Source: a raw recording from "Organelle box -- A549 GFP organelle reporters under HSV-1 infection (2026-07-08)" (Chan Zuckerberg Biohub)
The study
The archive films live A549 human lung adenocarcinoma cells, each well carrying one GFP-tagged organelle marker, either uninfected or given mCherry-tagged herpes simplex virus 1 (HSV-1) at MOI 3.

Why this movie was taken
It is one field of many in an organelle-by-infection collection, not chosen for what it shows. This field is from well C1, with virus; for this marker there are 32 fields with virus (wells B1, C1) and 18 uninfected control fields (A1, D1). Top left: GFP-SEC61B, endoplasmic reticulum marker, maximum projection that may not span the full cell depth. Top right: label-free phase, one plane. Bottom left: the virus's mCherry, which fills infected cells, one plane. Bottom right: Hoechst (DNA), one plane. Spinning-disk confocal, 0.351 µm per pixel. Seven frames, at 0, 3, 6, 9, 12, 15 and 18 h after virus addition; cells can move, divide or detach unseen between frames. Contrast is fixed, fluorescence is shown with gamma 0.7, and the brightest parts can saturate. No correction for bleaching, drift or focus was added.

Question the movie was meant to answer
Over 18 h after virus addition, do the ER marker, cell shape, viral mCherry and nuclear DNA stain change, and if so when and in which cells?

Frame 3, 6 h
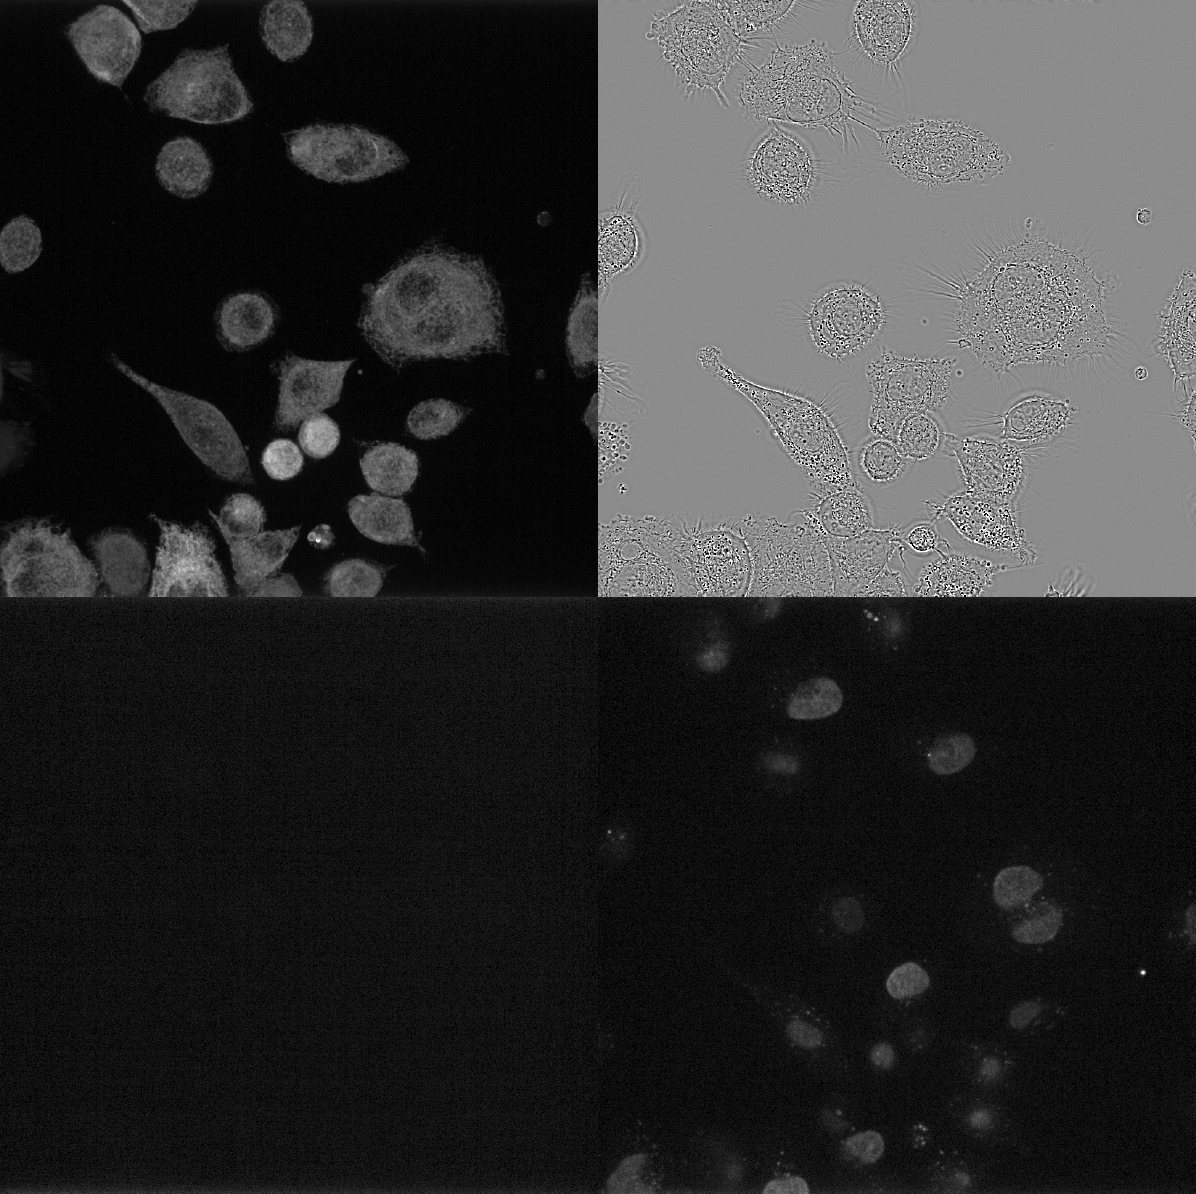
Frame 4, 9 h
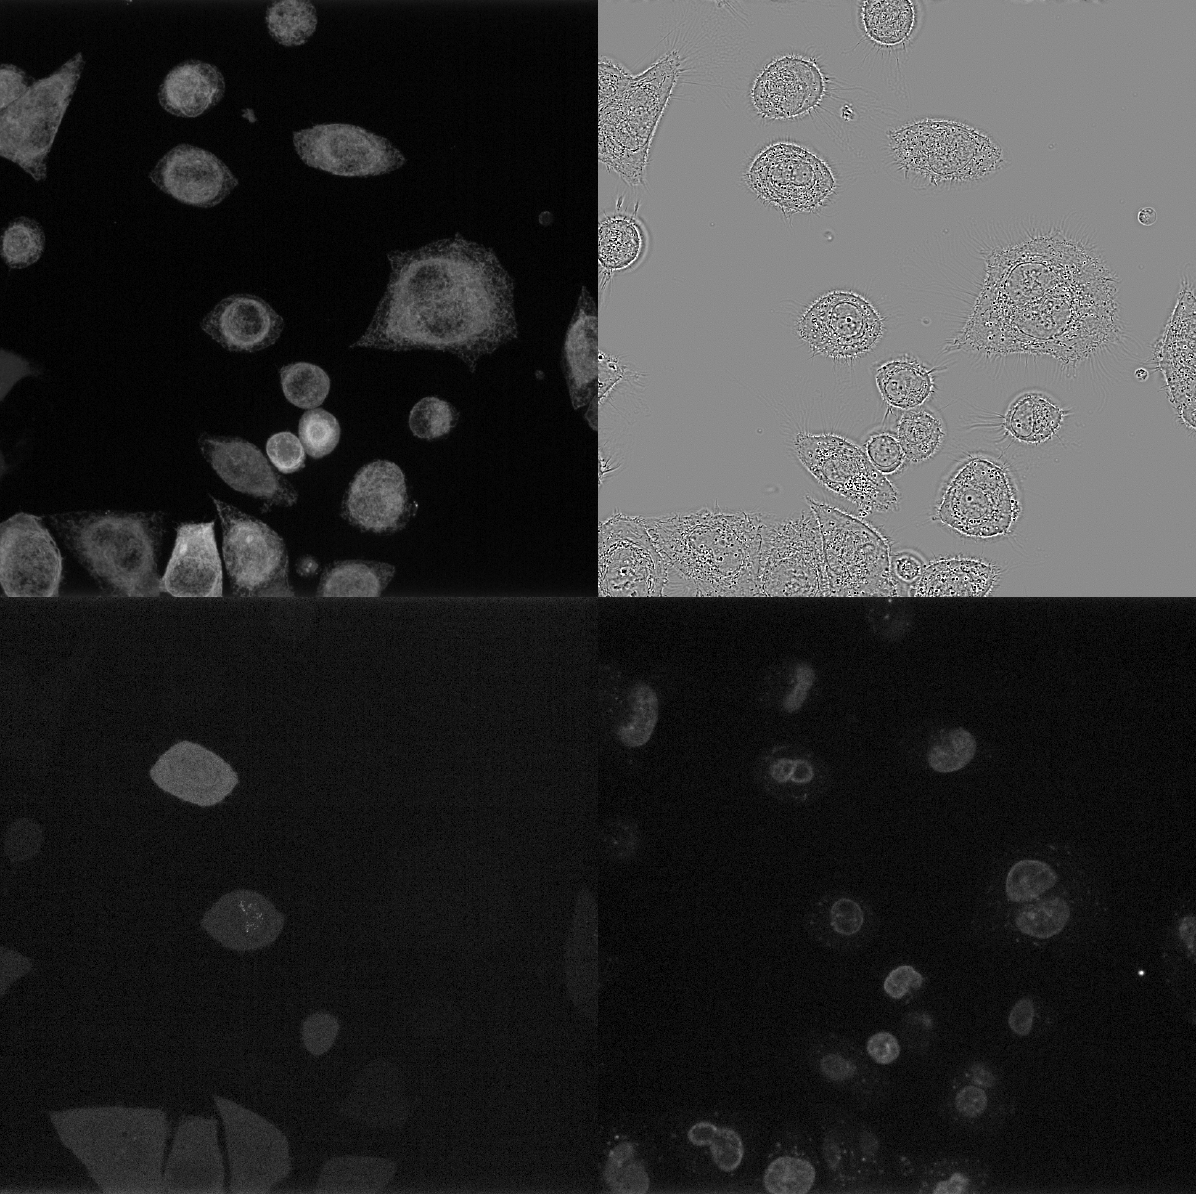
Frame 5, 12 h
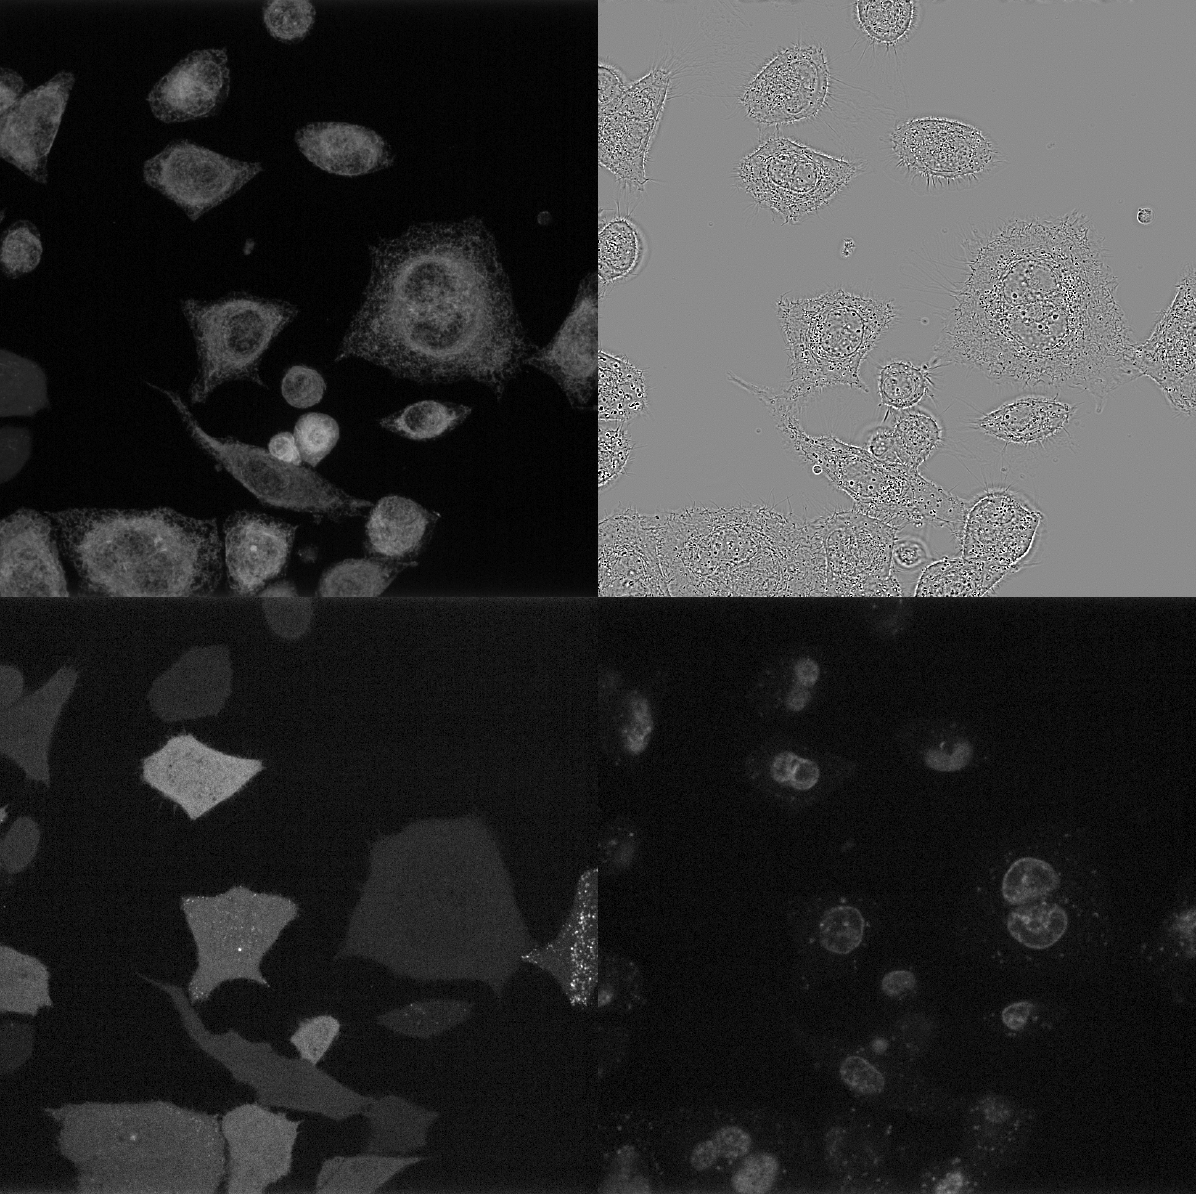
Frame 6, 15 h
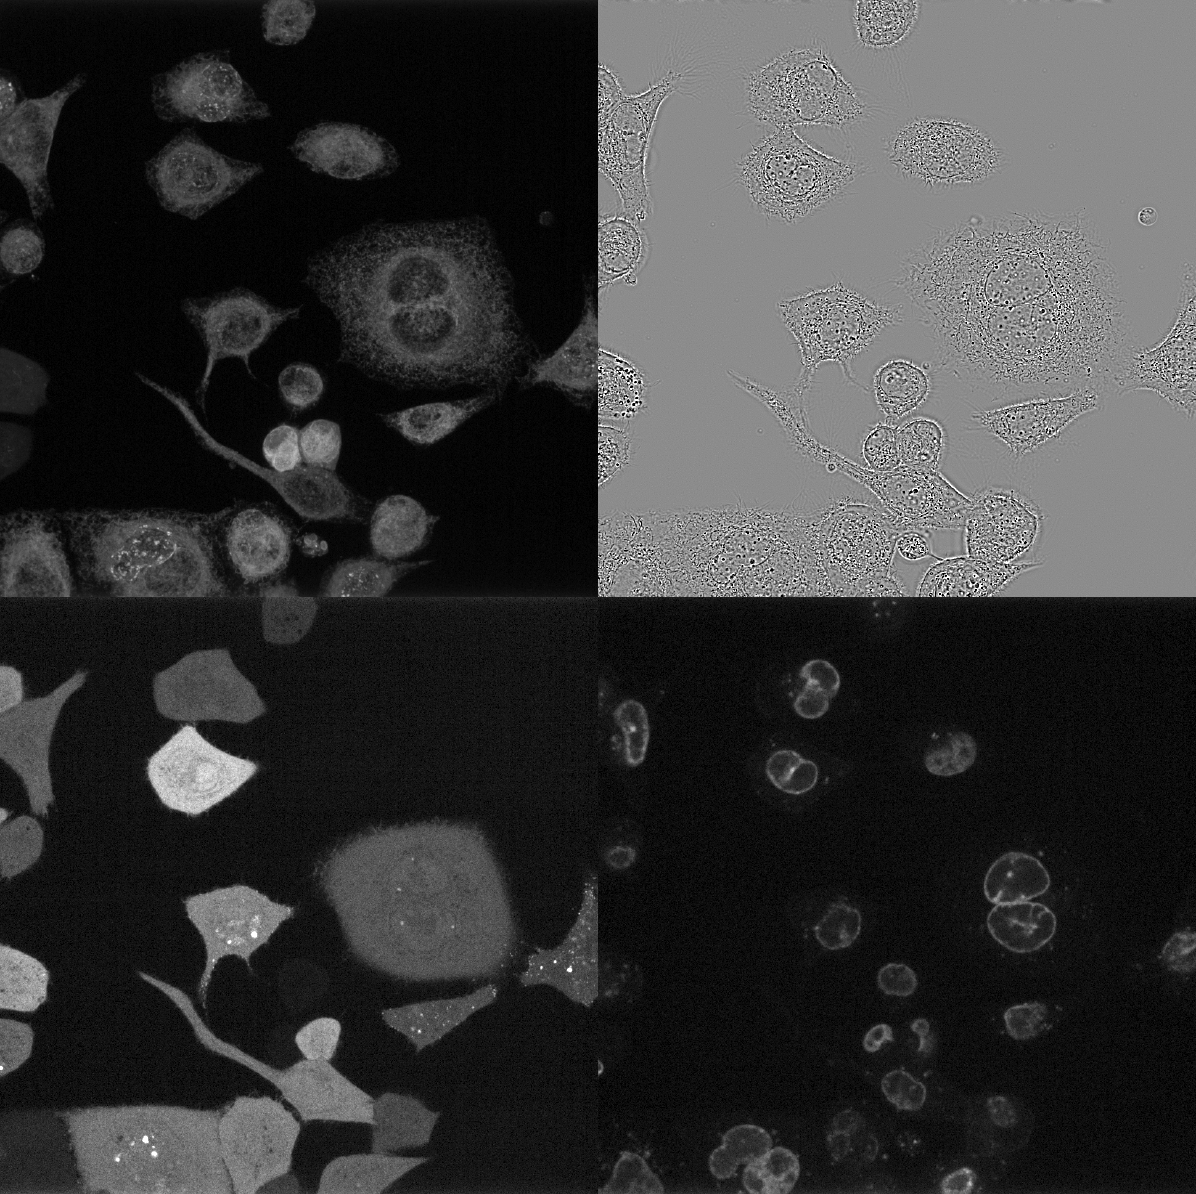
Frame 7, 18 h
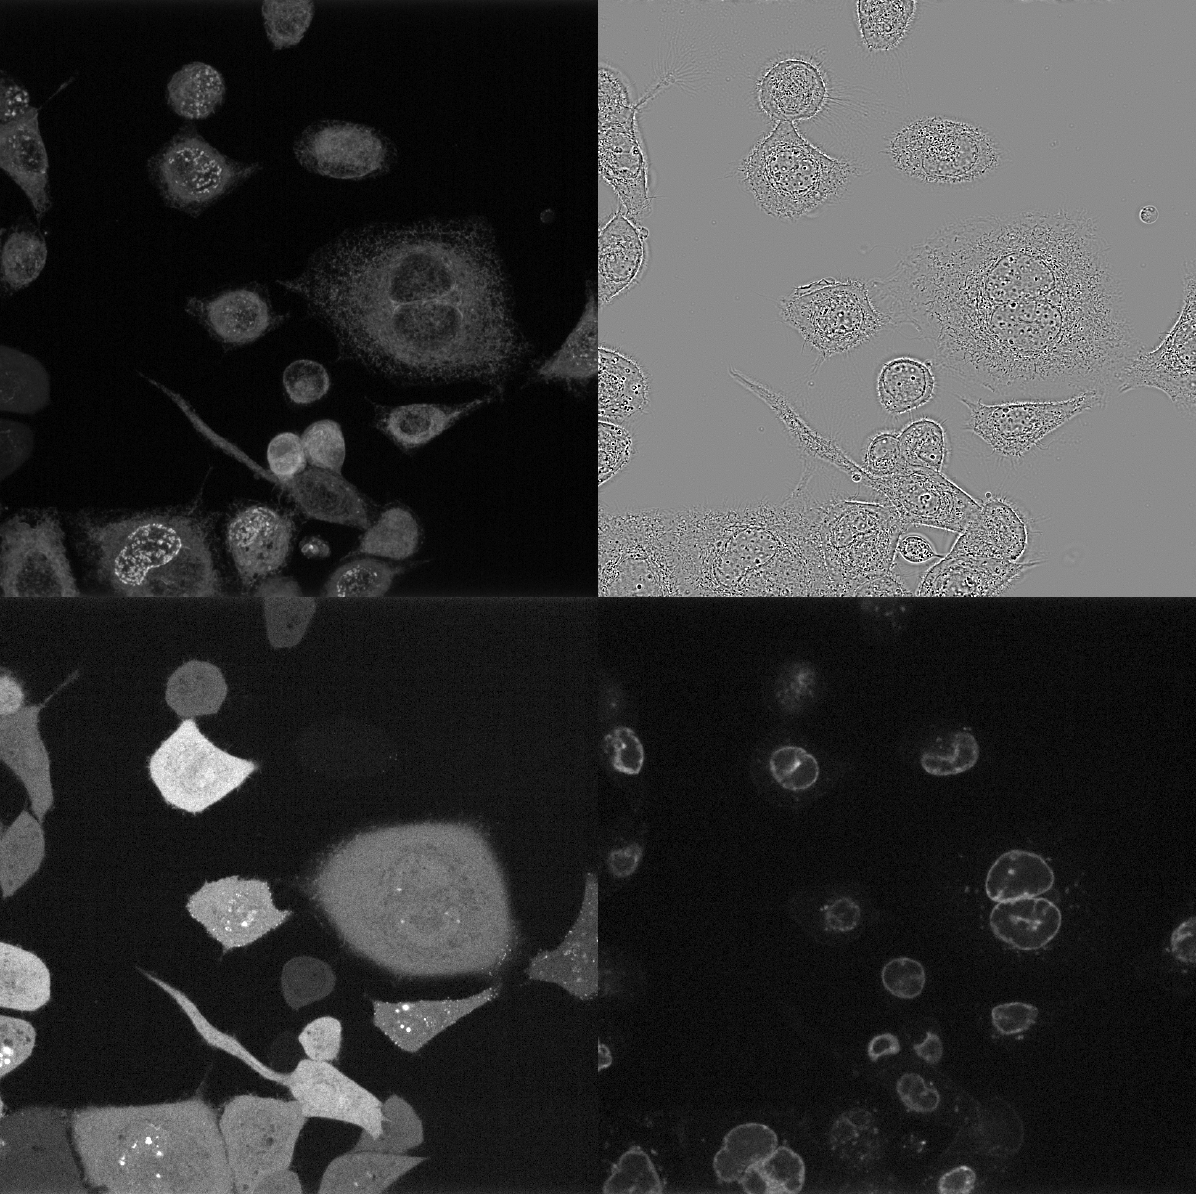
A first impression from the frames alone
SEC61B spots form over one nucleus of a fused cell but not the other. Frames: bright SEC61B spots cover the bilobed nucleus at 15 h and multiply by 18 h, while the second nucleus, inside the same outline with evened-out SEC61B and mCherry, has none. Inference: the trigger is local to each nucleus, such as stage of genome replication or capsid egress, and not the shared cytoplasm or marker level. Known: HSV-1 capsids bud through the nuclear envelope, which is continuous with the ER. Envelope folds, thickened membrane or ER whorls could all look like this. A cell with two nuclei in one cytoplasm is a natural internal control.

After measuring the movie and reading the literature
ER spots on some nuclei of fused cells
In two fused herpes-infected cells, bright spots of an ER membrane protein appeared late over the nuclei that came from one original cell and not over those from the other, although the two cells' contents had already mixed.

Limits first: no z-stack, capsid, egress or lamin marker was available, and fused cells were not counted across all fields. Cause is untested, and the stage explanation met contrary measurements.

HSV-1 copies its genome in the nucleus, and capsids leave through the nuclear envelope, which is continuous with the ER (established). A fused cell asks whether late envelope changes follow the common cytoplasm or each nucleus.

The observation holds. At 9 h two neighbours are separate: one with a bilobed nucleus and little SEC61B, one with a round nucleus and about 3-5 times more. At 12 h they share one outline and SEC61B has evened out; no spots on either nucleus. At 15 and 18 h the bilobed nucleus has 23 and 34 spots, the touching second nucleus 0 and 2, a larger ring of cytoplasm 2 and 2. The spots follow the bilobed outline.

It recurs once, less strongly. In B_1_2, another well, a binucleate bright cell and a dim cell with a bilobed nucleus fuse between 6 and 9 h. At 18 h two nuclei have 7 spots each and two smaller ones none. The spotted pair is traced by shape and position to the bright cell, across 3 h gaps. In the main movie the spotted nucleus came from the dim cell. So 2 of 2 cells with visible fusion are split by donor; 0 of 3 other multinucleate cells are, having no clear spots at all (by eye). Spots in general go with late infection: 21 of 83 nuclei at 18 h, 1 of 74 in controls.

The inference of a trigger local to the nucleus fits both fused cells. That it is replication stage fits the main cell, whose spotted nucleus has its DNA stain more at the rim (1.45 vs 0.94 at 18 h). It does not fit B_1_2 at 18 h, where both kinds are equally rimmed, nor the population at 18 h (1.01 vs 1.02, p=0.57). At 15 h brighter, not dimmer, nuclei had more spots. Egress remains a hypothesis. Nuclear size or height could matter: spotted nuclei are larger in both cells.

Could the processing have made this? A maximum projection puts envelope and overlying ER on one image and may omit depth, so it could hide spots on the second nucleus. It cannot easily make spots that follow one nuclear outline. In the main cell both nuclei are sharp in one Hoechst plane; in B_1_2 the unspotted ones are dimmer, so less safe. The second main nucleus is cut by the frame.

The nearest paper opened shows ER-protein puncta over KSHV-infected nuclei; envelope folds are known in HSV. None of the passages read compares nuclei in one fused cell; a relevant UL34 paper could not be opened. Two cells make this a lead, not a result.

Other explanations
1. Two unfused, overlapping cells (about 7%). For: 3 h sampling; mCherry level is uninformative in the main case. Against: SEC61B evened out from 0.43 versus 0.08-0.13; single outline for three frames.
2. Spots on the second nucleus missed because the projection does not span the cell (about 12% main, 25% B_1_2). For: the record warns of it; unspotted nuclei in B_1_2 are dimmer in Hoechst (0.037, 0.049 vs 0.068, 0.074) and may lie at another height. Against: both main nuclei have sharp outlines in the one Hoechst plane, but whether that plane lies inside the SEC61B projection is not stated, so this is an argument, not a test.
3. Cytoplasmic ER lying over the nucleus by chance (about 3% main). Against: spots follow the bilobed outline and are almost absent from a larger cytoplasmic ring.
4. Position, nuclear height, size or tension rather than viral stage (about 20%). For: larger nuclei carry slightly more spots per area (rho 0.28-0.29) and the spotted nuclei in both fused cells are larger as outlined. Shape alone fails: bilobed spotted in main, round spotted in B_1_2.
5. Different viral load per nucleus, or envelope make-up inherited from the donor: also nucleus-level, not separable here from the best explanation.
6. Marker level, bleed-through or saturation (about 2%). Against: no saturation; no correlation of spot density with mCherry or SEC61B level.

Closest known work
All opened papers were read only in passages around search words.
NEAREST OPENED: PMC12548478. KSHV-infected nuclei late after reactivation show infoldings and puncta of CCTα and VAPA, an ER protein. Same: late ER-membrane puncta over infected nuclei. Differs: virus, marker, fixed cells, no fusion.
PMC6681629: nuclear membrane folds and invaginations in HSV-1 lacking Us3, by electron microscopy. Differs: mutant virus, no SEC61B, no fused cells.
PMC8412291: HSV-2 egress complex deforms the envelope inward or outward depending on Us3, seen by fluorescence in transfected HeLa. Differs: no per-nucleus comparison in a shared cytoplasm.
PMC9892522: virions gather in nuclear herniations when DDX3X is depleted.
PMC9262197: HSV-1 organelle remodelling by X-ray tomography; cites ER condensing around the nuclear rim (Maeda et al. 2017, PMC5446647, UL34 and ER architecture). PMC5446647 could not be opened: overlap untested.
PMC6406291: capsid spots move to the envelope by 9 h; VAPB, not SEC61B.
PMC12716837: HSV-1 assembly mutants; passages read have nothing on nuclei differing in a syncytium. PMC6080407: opened, no match to the words.
Not opened (abstracts only): PMC6832731, PMC5378911, PMC8673650, chromatin margination.
LEFT AS NEW: nuclei from different donors differing in SEC61B spots inside one infected fused cell. Envelope deformation itself is not new.

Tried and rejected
Spot threshold 0.12: counted ER texture equally on both nuclei at 12 h (23 vs 21), rejected. 0.3, 0.5 and 0.8 agree in direction.
Spots as phase granules or mCherry puncta: no correlation in the bilobed nucleus. With Hoechst a weak negative correlation, just outside the shifted-image range (15 h -0.11 vs -0.09; 18 h interior -0.15 vs -0.10). These compare single planes with a projection and had no positive control, so they are weak.
Hoechst margination as a general predictor: 15 h, 1.19 in 15 spotted vs 1.00 in 58 unspotted, p=0.009, but rank correlation 0.17, p=0.11; 18 h, 1.01 vs 1.02, p=0.57. At 18 h 9 of 21 spotted nuclei have ring/core <1 and 12 of 49 unspotted have >1.3.
Mean Hoechst: brighter nuclei have more spots at 15 h (rho 0.30, p=0.004), the opposite of the main pair, where the spotted nucleus is dimmer (0.109 vs 0.181); not significant at 18 h.
mCherry or SEC61B level: no significant correlation. P values are uncorrected for several tests.
The automatic count is noisy: 9 control nuclei over all seven times reach >=6, and infected fields give a few before 12 h. It is used only for the late contrast; it was not checked nucleus by nucleus.
Ten literature searches found no paper on the effect.

